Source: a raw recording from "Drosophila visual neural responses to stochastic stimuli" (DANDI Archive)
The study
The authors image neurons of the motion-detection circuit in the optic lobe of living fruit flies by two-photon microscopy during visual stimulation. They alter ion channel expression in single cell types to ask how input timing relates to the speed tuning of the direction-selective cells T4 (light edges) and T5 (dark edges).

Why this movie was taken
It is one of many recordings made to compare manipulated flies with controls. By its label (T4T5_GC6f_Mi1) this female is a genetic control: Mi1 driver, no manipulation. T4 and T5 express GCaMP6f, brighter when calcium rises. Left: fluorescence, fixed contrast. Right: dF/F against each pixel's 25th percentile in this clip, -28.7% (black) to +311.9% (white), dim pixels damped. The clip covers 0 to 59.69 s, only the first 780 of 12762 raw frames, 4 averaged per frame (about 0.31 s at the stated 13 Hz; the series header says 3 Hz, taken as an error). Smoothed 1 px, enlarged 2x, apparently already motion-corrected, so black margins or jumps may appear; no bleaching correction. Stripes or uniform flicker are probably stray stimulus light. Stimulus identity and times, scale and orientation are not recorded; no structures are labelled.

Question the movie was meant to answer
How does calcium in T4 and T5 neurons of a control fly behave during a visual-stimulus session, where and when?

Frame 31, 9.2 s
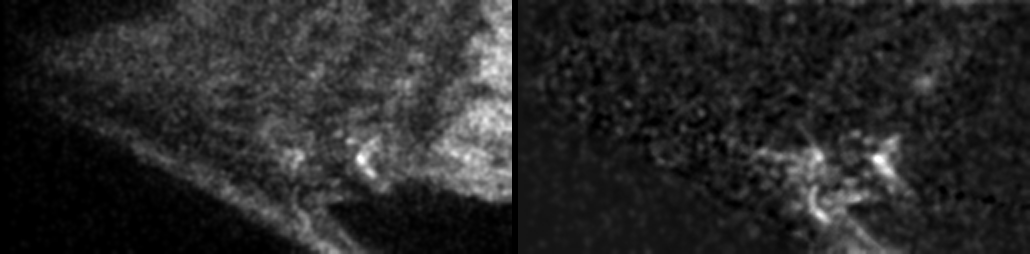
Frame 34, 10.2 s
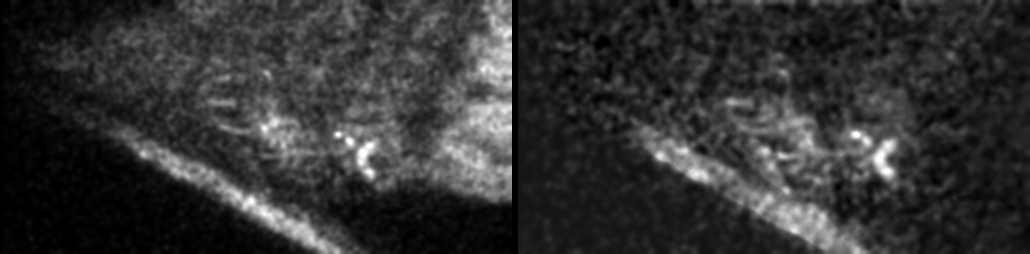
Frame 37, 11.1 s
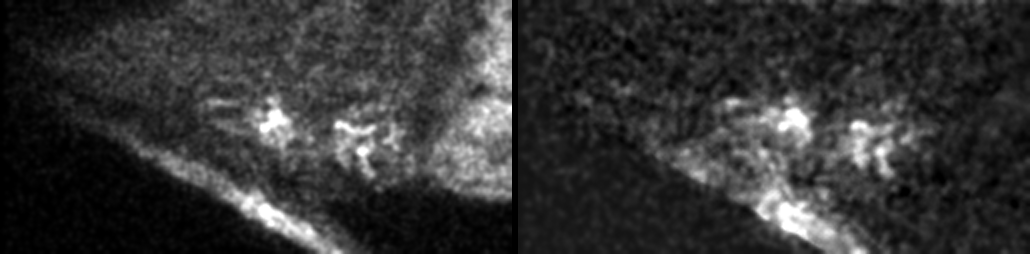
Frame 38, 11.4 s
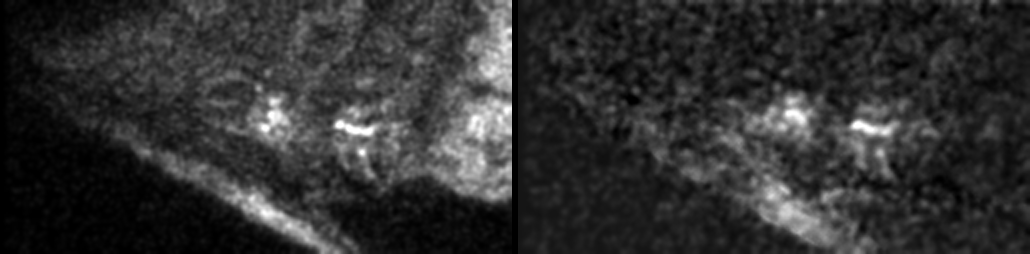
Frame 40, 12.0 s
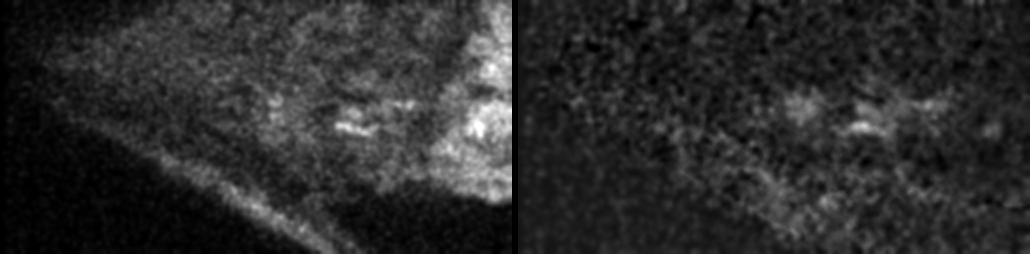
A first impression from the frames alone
The thin band loads calcium in every brightening episode and in neither darkening one. Seen: the band's lower stretch brightens strongly at about 10-11, 35.7-36.6 and 58.8-59.7 s, while stray light rises. It stays flat at 22-26 s and 46-48 s, although neurites beside the mass are clearly active then. Known: T4 dendrites lie in medulla layer 10 and T5 dendrites in lobula layer 1. Inference: the band is an ON-only T4 dendritic layer, so this plane would hold T4 inputs and T4/T5 outputs together. That would allow input and output calcium to be compared within one recording.

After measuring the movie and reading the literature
Thin band answers brightening, not darkening: likely T4 dendrites
In one minute of this fly's recording, a thin band beside the motion-detecting nerve endings lit up in all three brightenings and neither of two darkenings, as expected for the input branches of the light-edge cells (T4).

What could not be tested comes first. No marker, T4-only line or stimulus log is available, only the first 780 of 12762 raw frames were seen, and the source paper could not be opened. The anatomical name of the band and the moving-edge nature of the stimulus are inferences.

T4 and T5 share the lobula plate as output site, while their inputs are apart: T4 dendrites in medulla layer 10, T5 dendrites in lobula layer 1. A plane that also catches one dendritic layer should show a structure answering one contrast sign only.

In this fly the lower band does. It answers 3 of 3 brightenings (+213, +191, +163%) and 0 of 2 darkenings (+5, +8%; quiet maximum +10%). The second terminal mass answers both darkenings (+55, +69%). 99% of lower-band pixels are ON-only and none OFF; 55% of the second mass answers both. The response decays while the light stays high, and shifts are at most 0.4 px, so neither stray light nor drift explains it. Averaging four frames and 1 px smoothing cannot create a sign preference, though they could dilute a very brief OFF signal; clipping only lowers ON peaks. Excerpting limits the count to five episodes.

The main band patch repeats in 2 of 2 other controls with a band, after light correction: 15982834 ON +66 and +109%, OFF +11 and +6%; 15982315 ON +140 and +124%, OFF +15 and +6%, all OFF values within quiet range, while their masses answer OFF. Two further movies frame no clear band.

Against the reading: the upper band answers strongly in only 1 of 3 brightenings, a small rise at 0.3 s has no light change, the third, truncated brightening drives neither other control's main patch, and one stretch in 15982315 slightly exceeds quiet in both darkenings (+21, +23%; quiet +18%). In the CT1-TNT fly a similar band rises +170% in one darkening and also at constant light. ON-only behaviour is therefore claimed for this clip and, for the main patch, two other controls, not for the dataset.

The layout fits T4 dendrites: cell bodies beyond the wedge, fibres crossing a gap to the band. I put this at 0.82; the chief rival is that the two darkenings missed or failed to drive the band. Comparing inputs with outputs is possible in principle, but the terminals mix T4 and T5. ON-selective T4 is established and T4 dendrites have been imaged in the medulla. The observation is real and ordinary.

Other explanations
1) Lobula layer 1 (T5 dendrites): predicts OFF responses; 0 of 2 here and none above quiet in the main patch of two other controls. About 0.04. 2) Darkening edges missed the band's receptive fields or went in an undriving direction: 2 OFF episodes cannot sample all directions and the stimulus log is missing, so not excluded; countered by OFF responses of terminals (2/2 here and in two other flies) and by M10 holding all four T4 subtypes. About 0.09. 3) T4 axons or cell-body fibres rather than dendrites: fibres do join the band at the notch; still T4. About 0.04. 4) Stray light, motion, clipping or dF/F scaling: contradicted by; under 0.01.

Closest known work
Nearest opened: PMC7069908, a review of Maisak et al. 2013: T4 answers ON edges with little or no OFF, T5 the reverse, T4 in medulla layer 10. Same selectivity; it was separated by cell-type driver lines, not by compartment in a mixed T4/T5 recording. PMC13096777 (opened): calcium imaging of T4c dendrites in the medulla with a line that also labels T5; gratings, no ON/OFF comparison with terminals in the passages read. PMC5582866 (opened): T4 ON, T5 OFF, dendrite positions. PMC6797552 (opened): matching anatomy. PMC8371135 (abstract only): CT1 carries ON information to T5; bears on the CT1-TNT exception without reporting it. Left as new: only that the split is visible in single clips of this dataset, a practical point.

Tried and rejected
Stray light, motion and clipping. A hidden weak OFF response in this fly's band: 14-bin kymograph, slope on mass2, pixel z maps and window means found none, while the same measures found OFF in mass2 or ON in the band. A wave along the band: peaks within about 0.9 s at 0.31 s sampling, not resolved. 'No OFF in any band in the dataset': rejected, because of bandR in 15982315 and the CT1-TNT fly. Voltage-to-calcium dendrite/axon papers: not found.

